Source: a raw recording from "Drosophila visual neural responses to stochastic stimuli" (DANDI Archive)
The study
The authors altered ion channel expression in single cell types of the living fly's motion-detection circuit to ask how the timing of excitatory and inhibitory inputs relates to the speed tuning of direction-selective T4 (light-edge) and T5 (dark-edge) cells.

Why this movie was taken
It is one of many recordings comparing manipulated flies with genetic controls. This female is, by its label (T4T5_GC6f_SloRNAi), a control carrying the slo RNAi transgene with no target cell type. T4 and T5 in the optic lobe express GCaMP6f, which brightens as calcium rises (930 nm excitation). Left panel: fluorescence at fixed contrast. Right panel: dF/F against each pixel's 25th percentile in this clip, black -30.4%, white +252.1%, dim pixels damped. The clip covers 0-59.69 s, raw frames 1-780 of 12762, 4 averaged per frame (195 frames), assuming 13 Hz; the series header says 3 Hz, taken to be an error. Visual stimuli were used in the session, but what was shown here and when is not stored. Stripes or uniform flicker are probably stray stimulus light. Stored frames appear already motion-corrected, so black margins and jumps may occur; 1 px smoothing; no bleaching correction; scale unknown; orientation may be changed.

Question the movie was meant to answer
Where and when, if at all, does T4/T5 calcium fluorescence change in this control fly during the session's first minute?

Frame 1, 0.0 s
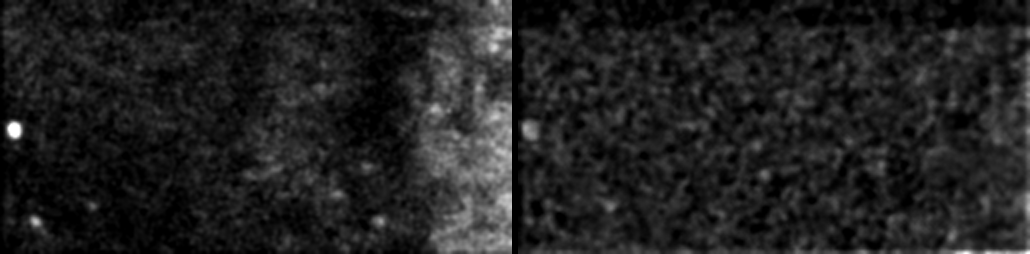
T4 and T5 cells are the first direction-selective neurons in the fly's motion pathway. From other work, T4 dendrites in medulla layer 10 and T5 dendrites in the first lobula layer combine excitatory and inhibitory inputs from neighbouring points in visual space, arriving with different delays. Motion in the preferred direction depolarizes the cell and opens voltage-gated calcium channels, and the axon carries the response to one of four lobula plate layers, each devoted to one direction (PMC5582866). GCaMP6f reports that calcium, lagging the voltage and smoothing it.

The slo gene encodes the BK channel, a calcium-activated potassium channel that helps repolarize neurons (PMC3628981). With no cell type driving the RNAi here, slo should be intact, so this fly shows how the circuit behaves with normal input timing.

At the start, the T4/T5 population looks close to its resting calcium level. Reporter signal is densest in a broad band at one edge of the field, mottled by rounded dark gaps; these are probably packed T4/T5 cell bodies, which in other work lie in the cortex of the lobula plate (PMC6797552). The fainter patch beside it, across a dark gap, is then probably lobula plate neuropil. The dF/F over both is mostly photon-noise speckle, with no layer or column standing out. One isolated compact spot is modestly raised, but it could be a cell body, a neurite or autofluorescent material.

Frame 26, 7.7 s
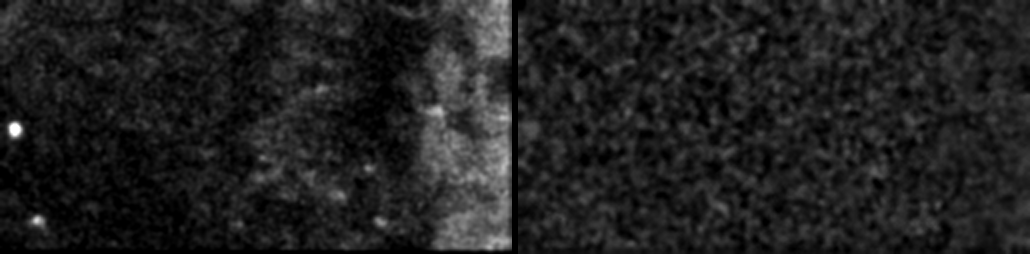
The T4/T5 neurites stay near resting calcium, with no sustained or layer-specific response. The dense band carries slightly raised patches in the first second or so, then settles into even speckle by about 2.5 s. One punctum at the border of the fainter patch flashes at 3.4 s and is gone in the next frame, with no neighbour following, so it could be a single small neurite or noise. T4 and T5 rest quietly because, in other work, they respond weakly unless an edge moves in their preferred direction, so this fits a period without effective motion for the cells in view. It cannot show that no stimulus was on. The early band patches lie where its mottled texture also shifts, so small tissue movement could produce them without any calcium change.

The isolated spot loses its elevation slowly and only in part, from about 65% above its baseline in the first second to about 45% by 7.7 s, with flickers where it jitters. Evoked GCaMP6f signals in these cells usually decay within a second or two, so bleaching is the likelier reason for such a slow, steady loss.

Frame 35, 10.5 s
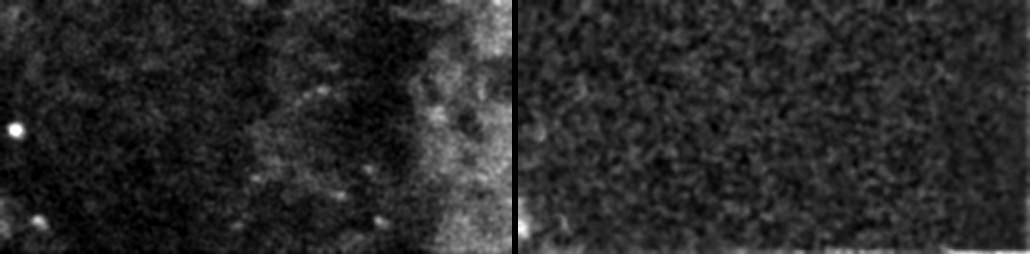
T4/T5 tissue starts to respond at the far edge of the field, while the neuropil between the isolated spot and the fainter patch stays quiet. From about 9.2 s a structure beside the smaller spot brightens in raw fluorescence, and by 10.5 s it has roughly doubled. The landmark spots wander by no more than a couple of pixels and show no shift that matches it, so sliding tissue cannot explain the rise; calcium entering T4/T5 neurites is more likely. It lies across a zone of thin parallel fibres from the lobula plate side, so these are probably neurites in the medulla or lobula, though the compartment is not resolved.

The whole field also begins to brighten at about 8.6 s, including the dark gap that holds little reporter. Cells would not raise calcium together in unlabelled tissue, so this is probably stray light from a display growing brighter. The visual scene has therefore probably begun to change just before these neurites respond.

The dense band shows no localized response, and the isolated spot keeps the one-sided rims expected when a bright object jitters.

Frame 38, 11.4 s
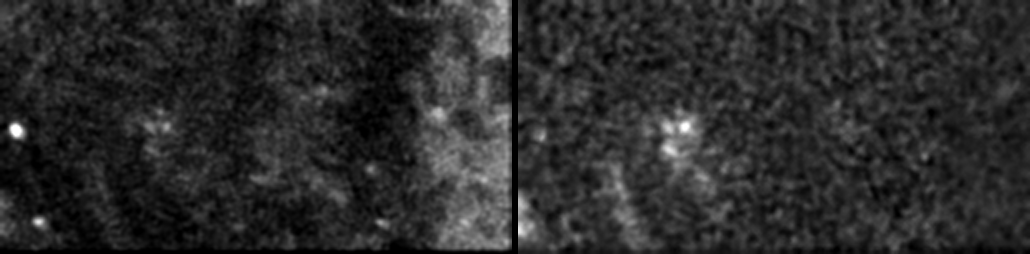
The T4/T5 response now reaches the dim neuropil between the isolated spot and the fainter patch. Weak dF/F specks at 10.8 s give way by 11.1 s to a branching cluster near the lower margin. By 11.4 s that cluster has largely faded, while a group of brighter puncta lies farther from the margin and a separate elongated streak glows nearer the small spots. Raw fluorescence rises in the same places while the landmark spots barely move, so displacement within the plane cannot explain it.

Neighbouring T4/T5 cells view neighbouring points in space, so a moving edge should activate them in turn, and this shift of activity is probably such a sweep. The field-wide background is still climbing, including the dark gap, so a bright region is probably growing on the display, as a light edge would make it. The streak runs like the thin fibres around it and is probably an axon or cell-body fibre carrying the calcium signal. The first cluster's loss within 0.3 s is fast for GCaMP6f, so a brief focus change or a wrong time base remains possible.

The dense band stays quiet, as expected if it holds cell bodies rather than active neurites.

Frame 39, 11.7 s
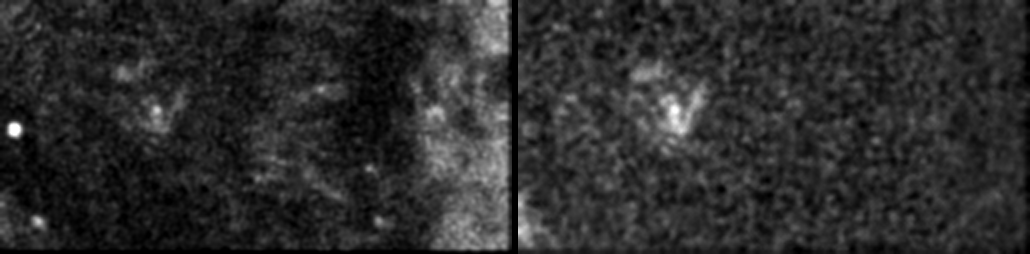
The T4/T5 response continues, and the active site has moved farther from the lower margin. The elongated streak seen at 11.4 s and the lower puncta have sunk back toward baseline. Calcium is now highest in a V-shaped pair of thin processes that overlaps and extends beyond the upper puncta, with a second, weaker patch newly raised beyond it. Raw fluorescence rises at both sites, while the landmark spots move far less than the activity does.

This third step in the same direction strengthens the reading of a sweep: neighbouring cells probably respond in turn as an edge crosses their receptive fields. The V could be two branches of one arbor or touching neurites of two cells. The advance is uneven, so it gives no speed.

The streak's rapid loss again looks fast for GCaMP6f. If the header's 3 Hz were right, each step would last about 1.3 s and such decay would be ordinary; a focus change also remains possible. The dense band stays quiet.

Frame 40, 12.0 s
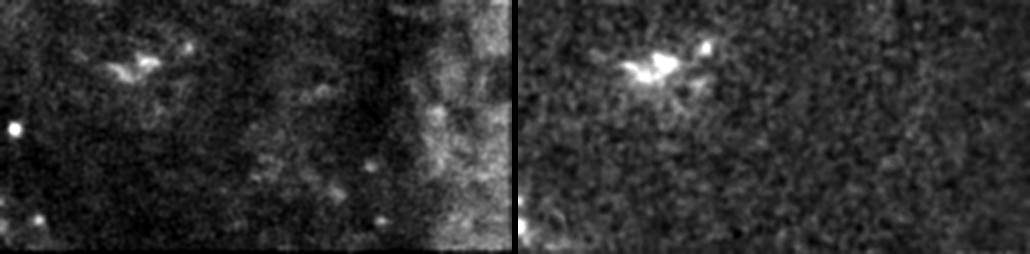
The T4/T5 response grows to its strongest so far and moves another step away from the lower margin. The weak patch that was just rising at 11.7 s becomes a bright, lobed cluster, with its core at or near the top of the dF/F scale. A separate compact punctum lights up beyond the tip of the V's outer limb. The V itself has sunk almost to baseline, leaving a faint trace at that tip. The isolated spot and its neighbour hold still, so the tissue has not slid within the plane.

The patch's rise before its peak fits cells being recruited in turn, probably as an edge passes across neighbouring receptive fields. The lobes are probably branches of one or a few T4/T5 arbors, perhaps axon terminals, but cell type and compartment are not resolved. The V's collapse is again fast for GCaMP6f, so the time-base and focus caveats remain. The dense band stays quiet.

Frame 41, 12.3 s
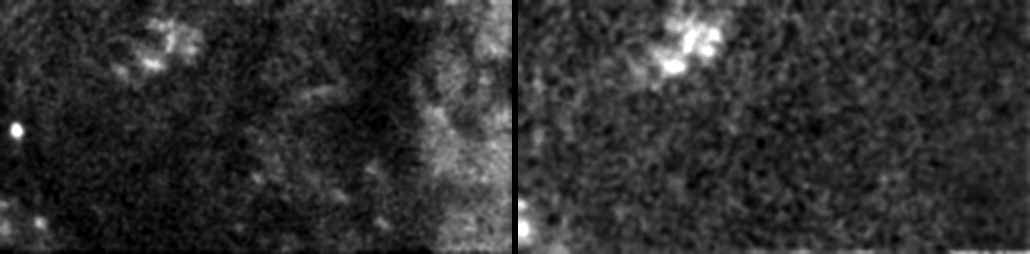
The T4/T5 response spreads another step away from the lower margin and becomes more divided. An elongated process and a second punctum light up beyond the lobed cluster, forming a loose group with the punctum already active at 12.0 s. The cluster's trailing limb, farthest from the dense band, falls almost to baseline. A compact part stays bright at or just beside its former core, so old and new sites now overlap in time, as expected if neighbouring cells are recruited in turn while GCaMP6f outlasts each activation. This is probably still an edge crossing their receptive fields; the separate spots could be terminals or branches of several cells.

The isolated spot and its neighbour shift slightly, too little to explain the new sites, but enough that the core's small displacement may be partly movement. The dense band shows no calcium rise, yet its raw texture rearranges around rounded dark gaps. That suggests a small focus change, which could have contributed to the trailing limb's rapid loss.

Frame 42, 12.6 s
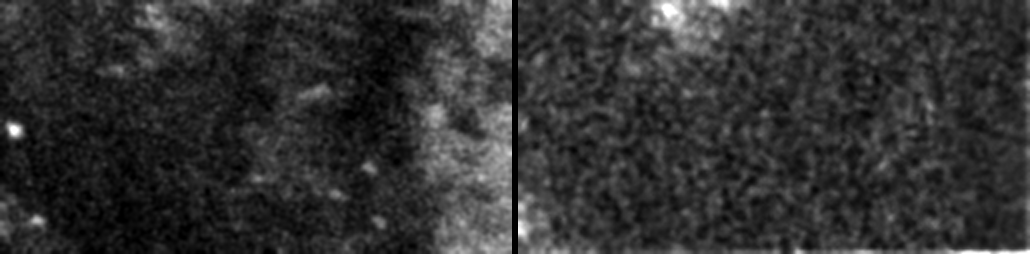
The T4/T5 response takes another step in the same direction and is now leaving the field. Calcium is highest in a compact site and a second patch right at the margin opposite where the sequence began, and raw fluorescence confirms at least the first. The cells beyond this edge cannot be followed, so the response may continue out of view.

Behind the front, the lobed cluster's last compact part is nearly back to baseline, while the process and puncta recruited at 12.3 s keep a weak, diffuse elevation. That order, with older sites quieter than newer ones, fits T4/T5 neighbours activated in turn and then recovering, probably after an edge has passed them.

The isolated spot and its neighbour move slightly toward the same margin, far less than the activity, so sliding within the plane cannot produce the step. The fall within 0.3 s is still steep for GCaMP6f, and a focus change may add to it. The dense band shows no response.

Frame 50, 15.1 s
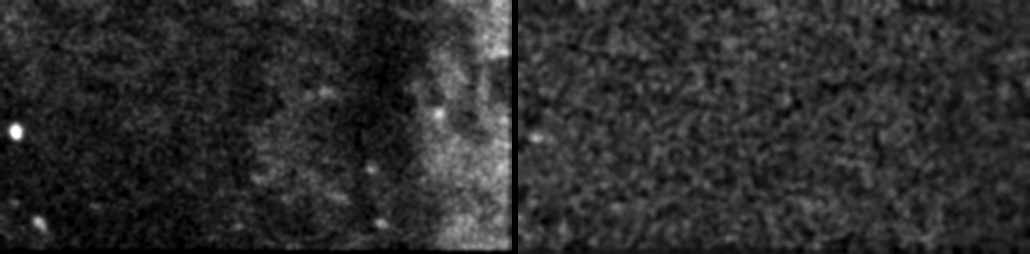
The T4/T5 response ends and the visible neurites return to rest. At 12.9 s only a small elevation remains at the margin where the sequence was leaving, while the sites behind it are already near baseline. By 13.5 s that last site is quiet too, and no second sweep appears through 15.1 s. The cells along this strip were therefore active for about two seconds on the assumed clock, one group after another, probably because a single edge crossed their receptive fields. Once it has passed, calcium is pumped out and GCaMP6f dims.

The structure beside the smaller spot peaks at about 12.3 s, nearly three times its earlier level, then declines smoothly over some two seconds. Such a rise and graded fall, unmatched by any lasting shift of the landmark spots, fits a calcium response in another group of T4/T5 neurites better than tissue moving in and out.

The neuropil background stays about 20% above its early level, and the dark gap has brightened too, so this is probably a brighter display leaking light rather than lingering calcium. At 15.1 s a small one-sided rise beside the isolated spot again fits displacement. The dense band stays quiet although its texture changes.

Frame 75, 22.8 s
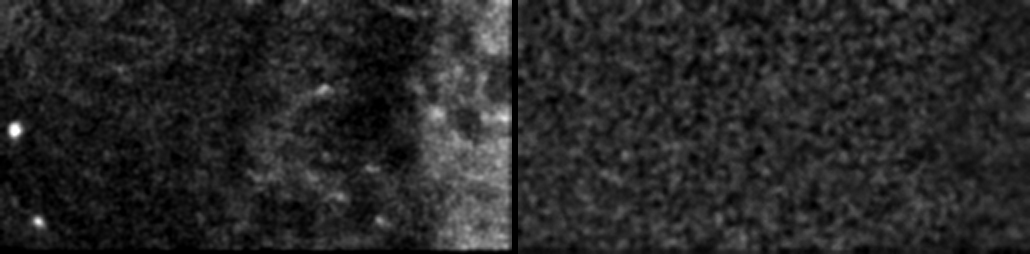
The T4/T5 neurites stay at rest for the whole interval. No process or punctum in the formerly active neuropil rises above the dF/F speckle, and no comparable sweep appears. The lack of lingering elevation suggests the earlier response left no sustained calcium load in these cells. What changes is the background: the field, including the dark gap, stays bright until about 20 s and then begins to dim. The display is probably steady and then darkening again, as a dark edge spreading over it would do. So a constant bright scene does not drive these cells, and the first part of the dimming does not reach receptive fields in view.

The brain keeps making small movements. The one-sided rise beside the isolated spot fades by 17.5 s, then returns weakly on other sides near 19.1 and 21.5 s, as expected when a bright object jitters. The dense band's texture also rearranges, with a larger rounded dark gap by 22.8 s, probably from a slight focus change around unlabelled profiles or cell nuclei. None of this lights up the neurites, so movement becomes a less likely cause of the earlier sweep, although a larger focus shift could still have contributed.

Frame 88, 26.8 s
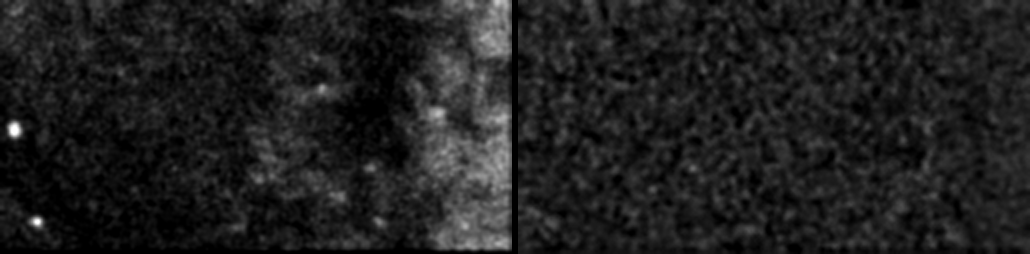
T4/T5 neurites respond again, weakly, in the same order as before. A punctum near the lower margin flashes at 23.1 s, close to where the first cluster lit up. A diffuse patch about halfway across the strip follows at 23.7 s, and fainter rises lie farther on at 24.3 s and at the opposite margin by 24.6 s. The strongest point thus moves steadily away from the lower margin, along the strip used by the first sweep and in the same direction. Each step is faint, with dF/F about 40-75% above the field against up to 200% in the first sweep, so any one alone could be noise; their order makes a second, weaker sweep probable.

The background falls across the field from about 20 s to 26 s, including the dark gap. If that is stray light from a darkening display, a dark edge is probably passing, and these may be T5 cells, which prefer dark edges, where the first sweep, during brightening, was mainly T4. Strips along the lower margin and beside the dense band rise at 24.0-24.6 s, so movement may add to the last two steps. By 25.5-26.8 s the neurites are quiet, and the dense band shows no response.

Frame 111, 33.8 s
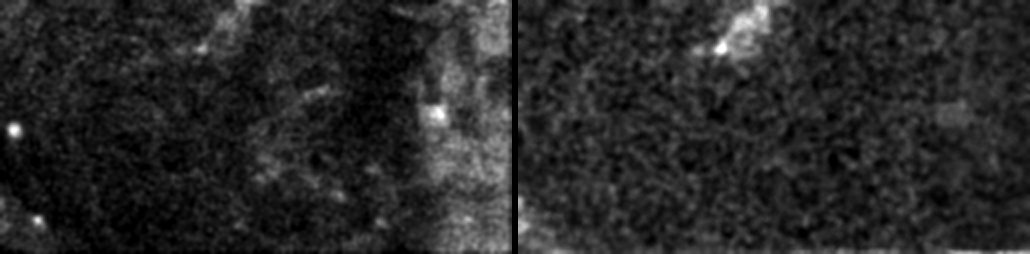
The T4/T5 neurites respond strongly again. Calcium is at baseline until 33.2 s; a patch lights up at the margin where the first sweep left at 33.5 s, and by 33.8 s it has become a branched process with a very bright punctum at its inner end, with matching raw fluorescence. The active site is moving inward, opposite to the first sweep. It also lies nearer the fainter patch than the sites the first sweep used at that margin, so other neurites are probably involved. The background starts to climb again in the same second, so a light edge has probably returned from the other side.

A compact, cell-sized profile in the dense band brightens at the same moment, by about 55% over its baseline, while its neighbours do not. Its shape and place hold, so this is probably one T4/T5 cell body filling with calcium as its neurites respond.

The structure beside the smaller spot rises again too, from about 33.2 s, while both landmark spots hardly move. It therefore behaves like responding T4/T5 neurites on the far side of the fibre zone, active again as the background climbs.

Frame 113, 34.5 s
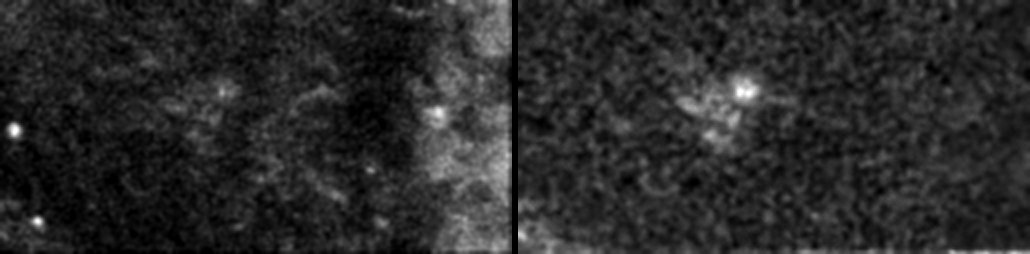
The T4/T5 response now advances from the margin toward the lower margin, opposite to the first sweep. The branched process and its very bright punctum fade by 34.2 s as a looser group lights up farther in. By 34.5 s a bright two-lobed site and weaker branches lie farther still, with matching raw fluorescence. The landmark spots barely move, so sliding tissue cannot explain this. Neighbouring cells are probably being recruited in turn by an edge moving the other way.

In other work, opposite directions drive different T4/T5 subtypes, with terminals in separate, neighbouring lobula plate layers (PMC5582866). The frames support that here: the active sites form a strip beside the one used by the first sweep, displaced toward the fainter patch and dense band by about a tenth of the field's width. These are therefore probably terminals of a different, oppositely tuned subtype in the next layer. A faint curved process ahead of the group may be starting to respond.

The dense band's bright profile falls gradually, from about 55% to 30% dF/F over 0.7 s, an ordinary GCaMP6f decay for a cell body. The structure beside the smaller spot also weakens after peaking at 34.2 s.

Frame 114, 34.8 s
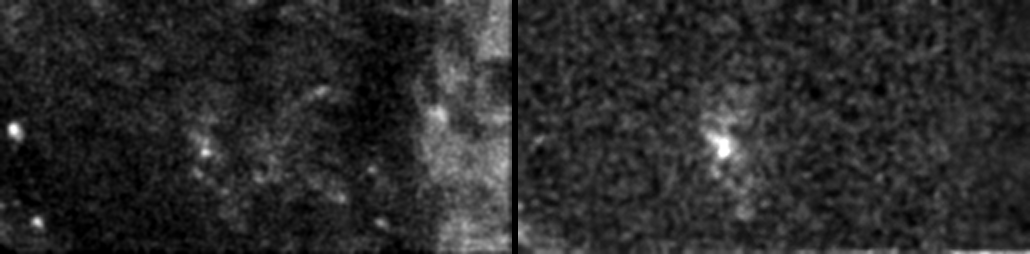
The T4/T5 response advances another step toward the lower margin and becomes more concentrated. The two-lobed site that was brightest at 34.5 s has sunk to a weak, diffuse elevation. Calcium is now highest in a compact core with a short side limb, and raw fluorescence rises there too. The limb overlaps a branch that was only weakly active at 34.5 s, and the core lies just beyond it, so these neurites were probably already being recruited. Fainter patches farther ahead may be the next to respond. This keeps the order expected if an edge is crossing neighbouring receptive fields in the direction opposite to the first sweep.

The landmark spots hold almost still, so sliding tissue cannot explain the step. The dense band's texture changes around a dark gap without a dF/F rise, so a focus change may add to the steep loss behind the front. The faint curved process noted at 34.5 s has not developed into a response.

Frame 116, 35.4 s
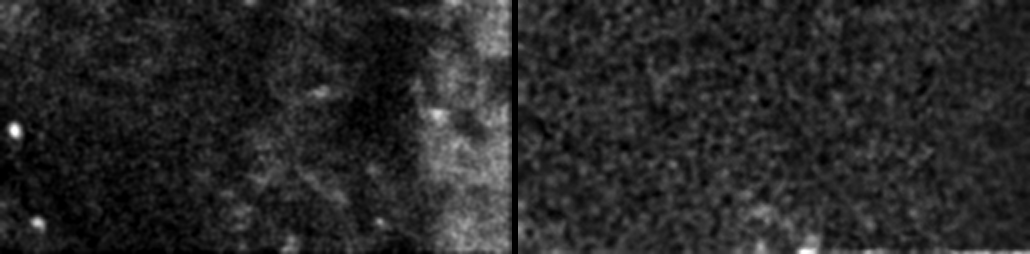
The T4/T5 response completes its crossing and is now leaving through the lower margin, near where the first sweep began but nearer the dense band. By 35.1 s the compact core of 34.8 s has faded, and calcium is highest in a punctum and a broader patch farther along. The broad patch overlaps one of the faint patches that lay ahead of the front, so those neurites were already being recruited. By 35.4 s they keep only a weak, diffuse elevation, while a compact site lights up at the margin, with matching raw fluorescence.

This second strong sweep thus runs back beside the first in about the same time, roughly two seconds, but along its own strip: only about a sixth of its active area was also active in the first. Two neighbouring layers, one active for each direction, are what oppositely tuned T4/T5 subtypes should give. The strip farther from the dense band would then be layer 1 and this one layer 2, if the band marks the posterior cortex, because layer 1 is the most frontal (PMC5582866). The landmark spots hold still, so in-plane movement cannot produce the crossing. The marginal site is less certain, because tissue entering at that edge also raises dF/F. Most of the dense band stays quiet.

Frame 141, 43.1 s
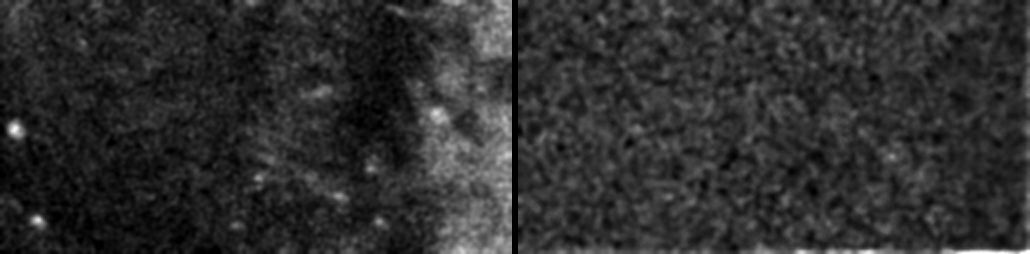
The T4/T5 response ends and the visible neurites return to resting calcium. The last active sites, at and just inside the lower margin, are already at baseline by 35.7 s, and no new site or sweep appears through 43.1 s. A loss within one 0.3 s frame is steep for GCaMP6f; at the edge of the field, tissue slipping out of view could help. No lingering elevation is left, so the neurites probably repolarize and remove calcium promptly once an edge has passed. The structure beside the smaller spot recovers more slowly, with a second modest rise near 36.3 s before it fades by about 38 s.

The background climbs on to a plateau by about 38 s and holds, again without driving these cells, so steady brightness is not what excites them.

The thin process and puncta between the fainter patch and the dense band remain visible in raw fluorescence while their dF/F stays near baseline, so these are resting, labelled neurites. One punctum near the band rises faintly at 43.1 s, but the strip along the lower margin brightens too, so slight movement is the safer reading. The dense band stays quiet.

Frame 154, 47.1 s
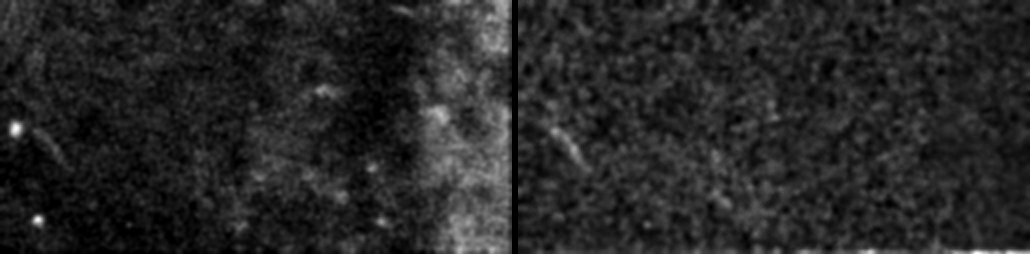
The T4/T5 neurites rest until about 45.8 s, then show a weak sweep in the direction of the second strong one. A small rise appears at the margin opposite the lower one at 46.2 s. At 46.5 s a diffuse patch with a faint thin extension toward the isolated spot lights up farther in, and it lingers to 46.8 s. By 47.1 s it is back to baseline and weak patches glow nearer the lower margin. These sites lie on or beside the strip used at 33.5-35.4 s and follow in the same order. The background has begun to fall again, so this is probably a dark edge moving that way and driving T5 cells weakly.

A slender process beside the isolated spot also brightens at 46.8-47.1 s. It runs with the thin parallel fibres there, so it is probably an axon or cell-body fibre of a responding cell.

The landmark spots hold still during the sequence. At 43.4 s the brain did jolt, throwing paired bright and dark rims around every spot, yet no moving front followed, so movement alone does not make a sweep. The dense band shows no response, although its dark gaps open at 46.5 s, so a focus change may add to the diffuse patch.

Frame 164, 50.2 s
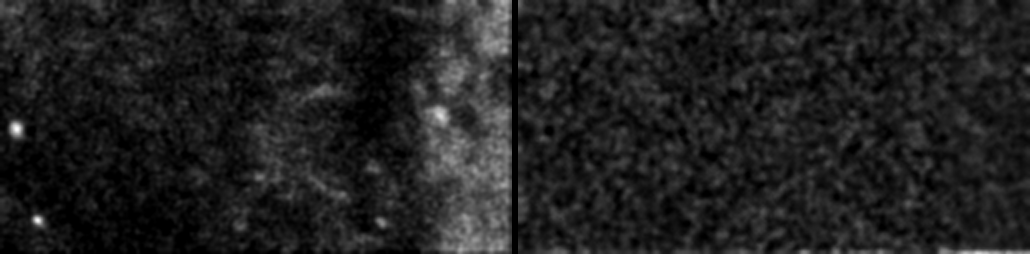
The weak T4/T5 sweep ends at the lower margin, and the neurites return to rest. At 47.4 s a compact bright punctum lights up near that margin, about 100% above the field, in the strip and near the place where the second strong sweep was last active. That completes the path begun at 46.2 s, so the separate rises were probably one faint crossing rather than scattered activity. A labelled punctum is already visible there at rest, which fits a neurite filling with calcium; its fall by 47.7 s is steep for GCaMP6f, so a focus change may sharpen it. The slender process beside the isolated spot is at baseline by then too, and no further site follows through 50.2 s.

The background keeps dimming across the neuropil and the dark gap until about 50 s, as it did from 20 to 26 s, more likely from a darkening display than from a shared calcium drop. A weak sweep on each dimming and a strong one on each brightening would fit a plane where T4 cells respond more than T5. The neurites between the fainter patch and the dense band stay visible but quiet, and the dense band shows no response.

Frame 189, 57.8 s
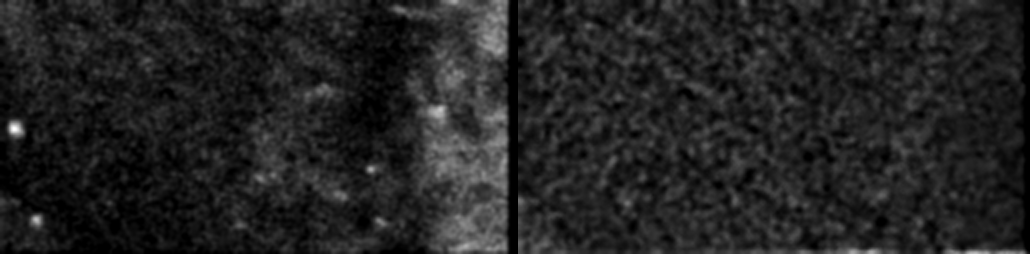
The T4/T5 neurites stay close to resting calcium, and no further sweep crosses the neuropil. The background is at its low level for most of the interval, so a steady dark display leaves these cells as quiet as a steady bright one. The nearest thing to a response is a faint curved process at 54.2 s, toward the margin where the first sweep left. Raw fluorescence rises slightly with the weak dF/F, but both are gone by 55.4 s with no neighbouring site following in order. A few T4/T5 branches may have taken in a little calcium, from a weak stimulus or spontaneously, though a brief focus change is equally possible.

From about 57 s the field starts to brighten again, dark gap included, and the structure beside the smaller spot begins to rise by 57.8 s, as it did before the first sweep.

At 52.6 s a crescent rises on one side of the isolated spot and then fades, again fitting a small displacement. By 57.8 s a blank margin appears beside the dense band, consistent with motion correction shifting the frame. The labelled neurites near the band remain visible but quiet, and the band itself shows no response.

